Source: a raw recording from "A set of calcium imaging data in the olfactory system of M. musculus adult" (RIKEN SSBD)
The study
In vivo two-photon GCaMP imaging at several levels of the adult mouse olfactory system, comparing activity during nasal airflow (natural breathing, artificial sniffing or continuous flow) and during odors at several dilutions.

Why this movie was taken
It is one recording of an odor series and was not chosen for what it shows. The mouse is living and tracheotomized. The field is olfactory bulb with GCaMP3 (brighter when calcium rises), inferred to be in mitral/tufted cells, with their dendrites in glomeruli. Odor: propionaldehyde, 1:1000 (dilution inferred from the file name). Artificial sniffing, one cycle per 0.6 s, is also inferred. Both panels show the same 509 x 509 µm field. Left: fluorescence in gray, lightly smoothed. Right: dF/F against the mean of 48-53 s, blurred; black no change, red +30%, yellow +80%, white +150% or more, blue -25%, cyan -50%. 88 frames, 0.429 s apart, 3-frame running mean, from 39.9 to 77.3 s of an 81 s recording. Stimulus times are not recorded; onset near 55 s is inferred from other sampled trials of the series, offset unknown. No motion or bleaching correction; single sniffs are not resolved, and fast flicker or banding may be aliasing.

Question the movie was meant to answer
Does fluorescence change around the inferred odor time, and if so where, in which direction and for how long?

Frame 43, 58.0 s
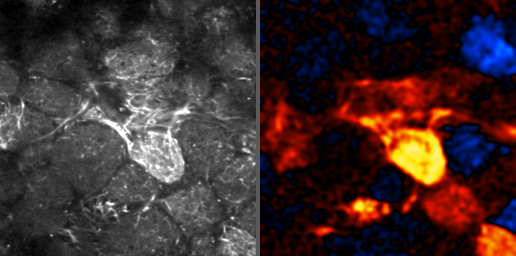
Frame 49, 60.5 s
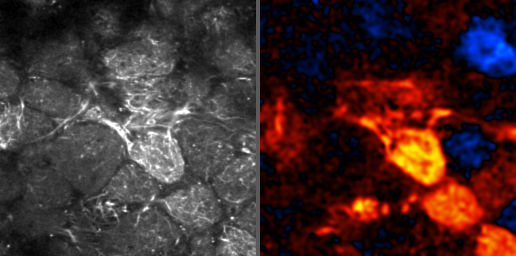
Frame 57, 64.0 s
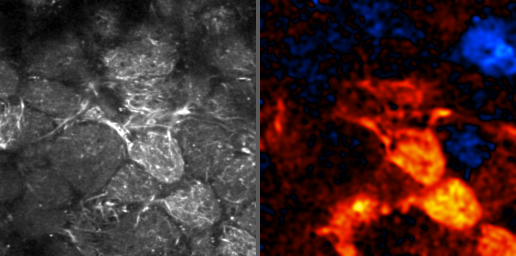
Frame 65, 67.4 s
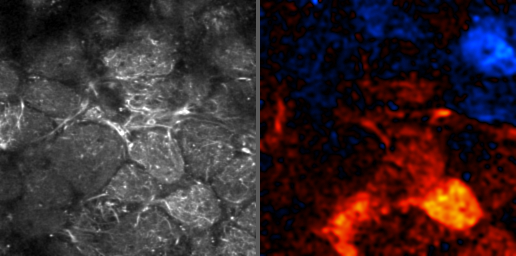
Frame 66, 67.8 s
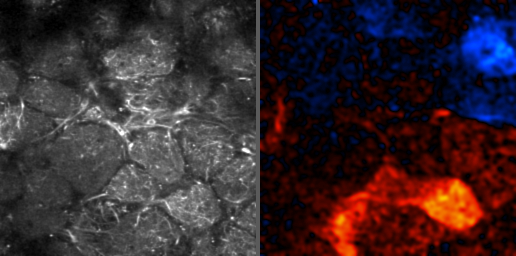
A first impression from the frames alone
Within one odor exposure the dominant output channel changes from the central to the late glomerulus. Seen: the central glomerulus peaks near +116% at 56.2 s and declines smoothly, while its neighbour climbs, overtakes it near 62.5 s and peaks near +63%. It is still near +48% at 69.6 s, when the central one is already below baseline. The notes report the crossing in two other trials, with a weaker late response. Established: glutamate imaging elsewhere shows adaptation in strongly driven glomeruli and slow growth in weakly driven ones (PMC8059884). Inference: the late glomerulus may have a less sensitive receptor reached as odor accumulates, or may be released from inhibition as the central channel weakens. Outlasting the inferred offset by several seconds suggests more than passive following of the stimulus.

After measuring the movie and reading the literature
A slow glomerulus outlasts its fading neighbour
During roughly 12 s of inferred odor, one spot of the mouse smell centre flares and fades while its neighbour brightens over several seconds and stays bright about 3 s longer; this repeats in three of three trials, but the neighbour clearly overtakes well before the odor ends in only one of them.

Limits first. Why the second glomerulus is slow cannot be tested here: there is no dilution series, odor-concentration trace or receptor-input imaging, and odor times are inferred. A change of lead well inside the odor appears in 1 of 3 trials, all from one glomerulus pair.

What is seen is still clear. Each glomerulus receives input from one receptor type, so two neighbours usually report two receptors. Propionaldehyde drives the central one to +115% at 56.2 s, after which it sinks. Its lower-right neighbour is at +12% then, reaches +62% at 63.5 s and passes it at 62.7 s. Drift is at most 0.3 pixel, and the slow area is a sharply bounded whole glomerulus. The first reader's numbers are right.

In 3 of 3 trials the late glomerulus half-rises at 60-61 s and half-falls near 71 s, 2.6-3.5 s after the central one. Three fast channels leave their trend at 67.4-68.3 s and a suppressed glomerulus begins to rebound at 67.0-67.4 s, so odor probably ended near 67 s. In both repeats the late glomerulus is on average still below the central one over 62.7-66.3 s, and the absolute-brightness crossing, at 66.6-67.8 s with shifted ROIs, cannot be separated from odor end. There the lead changes largely because the central channel switches off. A juxtaglomerular patch also stays brighter until 66.1 s in main and 67.4-67.8 s in the repeats, so 'dominant output channel' is too strong.

The repeatable result is kinetic: slow to start and slow to stop. The three-frame average blurs only about 0.4 s, and the same indicator falls quickly next door, so processing and indicator decay are unlikely causes.

I favor slow excitatory drive at about 50%. A slowly building concentration read through a threshold fits best in 2 of 3 trials; release from central inhibition fits best in the third. Against release, the late glomerulus shows no net rise when the central one collapses in 3 of 3 trials, while two other glomeruli rise 10-23%; but losing odor at that moment could hide it. Slow odor supply also remains possible.

The nearest work I opened, PMC8059884, already shows adapting strong glomeruli beside slowly recruited weak ones and prolonged signals after odor. Slow patterns survive block of multisynaptic excitation in PMC8578712, and M/T activity for seconds after odor is in PMC13066794. The record names no paper, searches found none, and Figure S4 could not be examined. What remains is one repeatable example of a known kind.

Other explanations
1. RELEASE FROM INHIBITION AS THE CENTRAL CHANNEL FADES (about 20%).
For: a slow filter of (pulse minus central) beats the plain low-pass in 3 of 3 trials and the threshold model in 1 of 3. The one trial with faster central decline has the larger late response.
Against: when central collapses, late shows no net rise in 3 of 3 trials (68.7 s against 66.1-67.0 s: -6.6, +0.3, -4.6%), while the suppressed neighbour and the triangular glomerulus rise 10-23% in 3 of 3. Loss of excitation at that moment could mask a release; late holding nearly level in the repeats is compatible with both. The model still needs a slow time constant of 3.1-3.5 s. Not excluded.

2. DELIVERED ODOR BUILDS OR CLEARS SLOWLY OUTSIDE THE NOSE (about 15%).
For: no concentration record; a low-sensitivity channel would report it while others saturate.
Against: sharp start and stop of fast channels; upper tuft flat in 2 of 3 trials (-0.11, +0.16%/s), but it declines in repeat 6 (-0.58%/s). Not excluded.

3. POST-ODOR REBOUND ADDED TO THE TAIL (about 10% as main cause, possible contributor).
For: neighbours rebound then; small bumps of 5-6% in main and repeat 5.
Against: no bump in repeat 6; no net rise in 3 of 3; cannot explain the slow rise.

4. IMAGING ARTEFACT (about 3%).
Against: drift test, whole-glomerulus half-rise map, same indicator falling within about 1.5 s in the central glomerulus. Bleed-through is confined mainly to the border.

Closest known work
NEAREST: PMC8059884 (opened). Glutamate onto M/T dendrites in mouse glomeruli. Same: one odor gives transient responses, slow 'facilitating' rises, and prolonged increases returning slowly after odor; higher concentration makes strong glomeruli adapt and recruits slowly rising weak ones in one field (Fig. 5E), so relative patterns change. Glutamate and calcium slow patterns correlate (r=0.87, anesthetized). It suggests sorption or clearance kinetics for odorant differences in coupling. Differs: mostly glutamate, 2-4 s odor, other odorants. What is left as new: one adjacent pair over about 12 s of propionaldehyde, with a 2.6-3.5 s longer hold, in calcium. That is an example, not a principle.

PMC8578712 (opened): distinct slow patterns persist after blocking multisynaptic excitation, favoring sensory drive; differs in odors and preparation.

PMC13066794 (opened): M/T glomerular dendrites, 5 s odors; separate ON and OFF groups, post-odor activity lasting seconds, release from inhibition suggested. Differs: ON and OFF ensembles nearly exclusive; our late glomerulus is active in both periods.

PMC6768483 (opened): OSN glomeruli; regional spread in rise times, discussed with airflow and sorption; not a 12 s exchange.

PMC4585128 (opened; one passage returned): 30 s odor habituation attributed to reduced peripheral input; bears on central decline.

PMC3610170 and PMC4672005 (opened): M/T temporal change with sniffing, concentration and adaptation; not this pairing.

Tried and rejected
- Drift, duplicated frames, saturation: none explains it.
- Bleed-through from the central glomerulus: raised early signal mainly in rows nearest the border; sharp whole-glomerulus block in the half-rise map.
- Late trace as a leaky integral of the central trace: worst of the three models in a check, in 3 of 3 trials.
- Release models, added on checking: competitive, so release was raised to about 20% rather than rejected.
- Single exponential rise: unusable (tau 9, 21, 634 s); no rise constant claimed.
- Higher effective concentration in the main trial: its onset and offset are both slightly earlier, so timing explains part; not pursued.
- Withdrawn from my first draft: 'patch above late until odor end' in main (true only to 66.1 s); 'tuft flat for 10 s' (2 of 3 trials).
- Checks stopped on script errors; rerun in checks.
- Processing: the 3-frame running mean blurs about 0.4 s each way, too little for a 2.6-3.5 s persistence, but enough that repeat dF/F crossings cannot be firmly placed before odor end. The excerpt ends at 77.3 s and baseline is only 48-53 s, so slow recovery of the below-baseline central signal is not seen. No projection is stated for the field.

